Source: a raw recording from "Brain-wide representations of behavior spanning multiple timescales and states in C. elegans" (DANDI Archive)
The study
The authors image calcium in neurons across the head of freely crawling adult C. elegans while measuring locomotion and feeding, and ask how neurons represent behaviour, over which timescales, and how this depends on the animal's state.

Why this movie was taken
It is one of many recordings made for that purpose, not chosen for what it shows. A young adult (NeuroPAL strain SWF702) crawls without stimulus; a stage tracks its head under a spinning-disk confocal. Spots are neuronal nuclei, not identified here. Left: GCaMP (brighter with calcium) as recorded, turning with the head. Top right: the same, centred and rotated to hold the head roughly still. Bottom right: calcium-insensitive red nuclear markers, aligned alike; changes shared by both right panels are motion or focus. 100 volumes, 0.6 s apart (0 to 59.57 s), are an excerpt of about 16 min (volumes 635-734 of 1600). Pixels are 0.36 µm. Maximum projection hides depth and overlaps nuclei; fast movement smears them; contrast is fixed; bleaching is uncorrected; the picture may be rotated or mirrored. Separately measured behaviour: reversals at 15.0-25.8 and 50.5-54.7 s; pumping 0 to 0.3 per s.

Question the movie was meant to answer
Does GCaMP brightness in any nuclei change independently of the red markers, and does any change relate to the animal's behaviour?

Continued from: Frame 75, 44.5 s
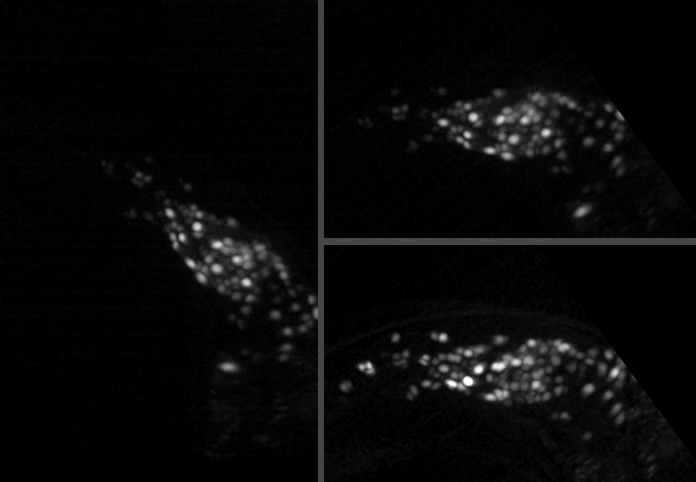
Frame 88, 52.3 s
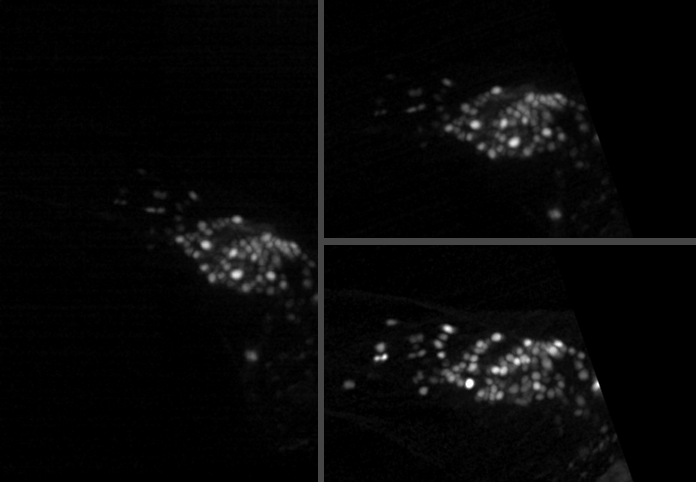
The worm switches from forward crawling to its second reversal, measured from 50.5 s, and different neurons respond from those that led the first. The cell that becomes brightest lies between the central reversal neuron and the margin opposite the file. It creeps up from about 48 s, jumps by almost a third at 50.5 s and leads at 52.3 s, with only a small red gain. The same cell rose modestly in the first reversal and kept that level, so it is probably driven by backing, with some rise beforehand. The central neuron that led the first reversal gains only slightly and stays modest, and the file-side margin neuron has not clearly joined.

Forward-active cells fall. The central one just ahead of the rear neuron halves between 50.5 and 51.7 s with red nearly steady, and the rear neuron, brightest at 49.9 s, loses about a third with less red loss. Their second fall at reversal onset makes suppression during backing the best-supported link to behaviour here.

The nose bends toward the file at 49.9 s, just before backing, as at 13.8 s, and the bend then relaxes. The redless spot behind the ganglia shows no steady decay; it leaves view at 51.1 s and is dimmer at 52.3 s.

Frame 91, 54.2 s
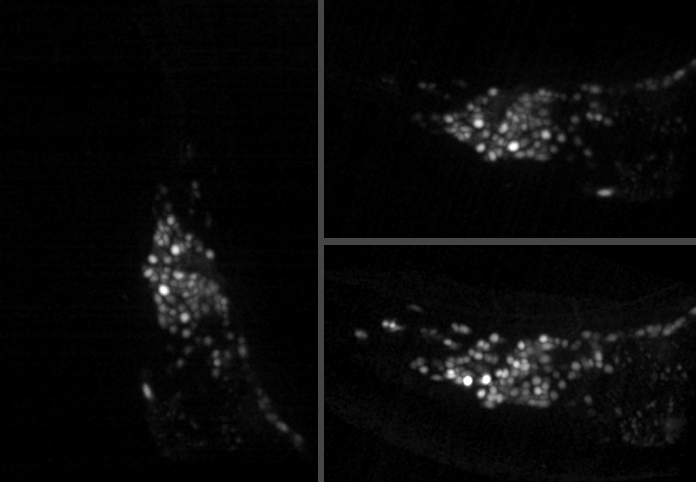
The worm is within about half a second of ending its second reversal, and the bend behind its head changes sides. The neck curves away from the file at 52.3 s, straightens by 53.6 s, and by 54.2 s the body behind curves toward the file while the ganglia stay fairly straight. Such a bend reaching the neck before the head fits a wave travelling headward during backing, with ventral muscle probably taking over from dorsal.

The neuron that jumped at reversal onset stays brightest through this switch, with only weak red, so its signal follows backing better than bend side. The first reversal's central neuron stays modest, and the file-side margin neuron still has not joined, so their strong recruitment was not repeated in this shorter reversal. The rear neuron and the forward-active central one remain low, the latter at about 40% of its level at onset, which fits suppression lasting through backing.

The redless spot behind the ganglia brightens again from 52.9 s. It still has no red counterpart, so depth cannot be excluded, and the isolated neuron beside it remains dim.

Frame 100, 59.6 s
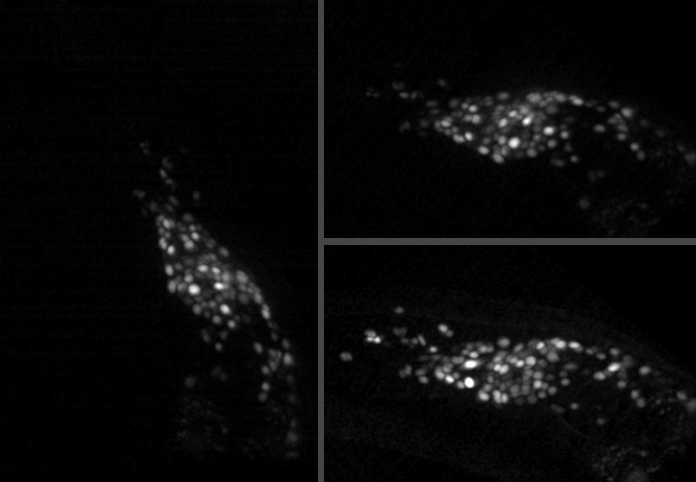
The worm ends its second reversal (measured at 54.7 s) as it ended the first: by 55.4 s the head curls strongly toward the file side, probably through ventral head muscle, then uncurls within about 1.2 s. From 57.8 s the neck curves away, so a sharp ventral head bend again marks the end of backing without becoming a sustained deep turn.

The neuron that led this reversal outlasts backing. It stays among the brightest through both bend directions to 59.6 s, slightly weaker at the end, with red steady. Slow calcium clearance may contribute, but the central neuron that led the first reversal also lingered, so persistence may be common to reversal-active cells. The forward-active central neuron dims briefly at 58.4 s, then more than doubles from its low during backing and is very bright at 59.6 s with weak red, repeating the recovery after the first reversal. The rear neuron regains only a little.

The redless spot behind the ganglia fades gradually from 56.0 s. Without a red reference this cannot be read as a calcium decay.

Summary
Head neurons of *C. elegans* exchange signals in the nerve ring. Command interneurons there set crawling direction, and head motor neurons bend the head dorsally and ventrally. In this movie the worm crawls forward with alternating head bends until 15.0 s, backs up until 25.8 s, and then crawls forward again. It backs up once more at 50.5–54.7 s. The head curls toward the presumed ventral side as each reversal ends, but neither curl becomes a sustained turn.

A rear neuron, a central one and one on the margin opposite the file brighten together at 2–6 s and stay bright during forward crawling. All three fade in the first reversal; the rear neuron and, probably, the central one recover and fall again in the second. A more anterior central neuron and a file-side margin neuron, bright at 0 s, rise again from about 18–19 s and outlast the first reversal. A different neuron, nearer the margin opposite the file, leads the second. An isolated neuron behind the ganglia stays raised, with fluctuations, until about 27 s, then falls and stays dim.

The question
GCaMP does change independently of the red markers. The rear neuron more than triples at 2.4–4.8 s, and the forward-active central neuron halves at 50.5–51.7 s, with much smaller red changes. Some striking events fail this test: the isolated neuron's flares at 19.9 and 25.9 s and the margin neuron's drops at 25.3 and 31.3 s largely appear in red. The bright spot that appears at 43.3 s has no red counterpart and is not the isolated neuron.

The link to behaviour is suggestive. The forward-active cells fall in both reversals and recover to differing degrees afterwards. Reversal-active cells differ between the two: the pair that led the first gains little in the second. In another worm of this dataset, two nuclei in similar positions to that pair were bright in all three reversals and faded between them. However, there are only two reversals here, nuclei overlap, the brightest saturate the display, and the central forward cell could not be followed without a gap from 20 to 28 s. Pumping was too sparse to test.

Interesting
1. Reversal-related activity may outlast backing. The anterior central neuron stayed bright for roughly 10 s after the first reversal, and the second reversal's leading neuron was still bright 5 s after it. At 0 s the first pair was bright while forward cells were low, as just after 25.8 s, perhaps because of an earlier, unseen reversal. Confidence is moderate. Check volumes before 635 and fit traces with GCaMP decay included.

2. The file-side and anterior central pair rose only 3–4 s into the 10.8 s reversal and hardly at all in the 4.2 s one. Slow recruitment could make their activity depend on reversal duration. Confidence is low. Compare activity with duration across all 16 min, and cut reversals short optogenetically.

3. The second reversal's leading neuron stepped up by about a third in the first reversal, held that level for about 25 s, crept up from 48 s and jumped at 50.5 s. It may accumulate over successive reversals or anticipate them. Confidence is low to moderate. Identify it by NeuroPAL and align its trace to every reversal onset.

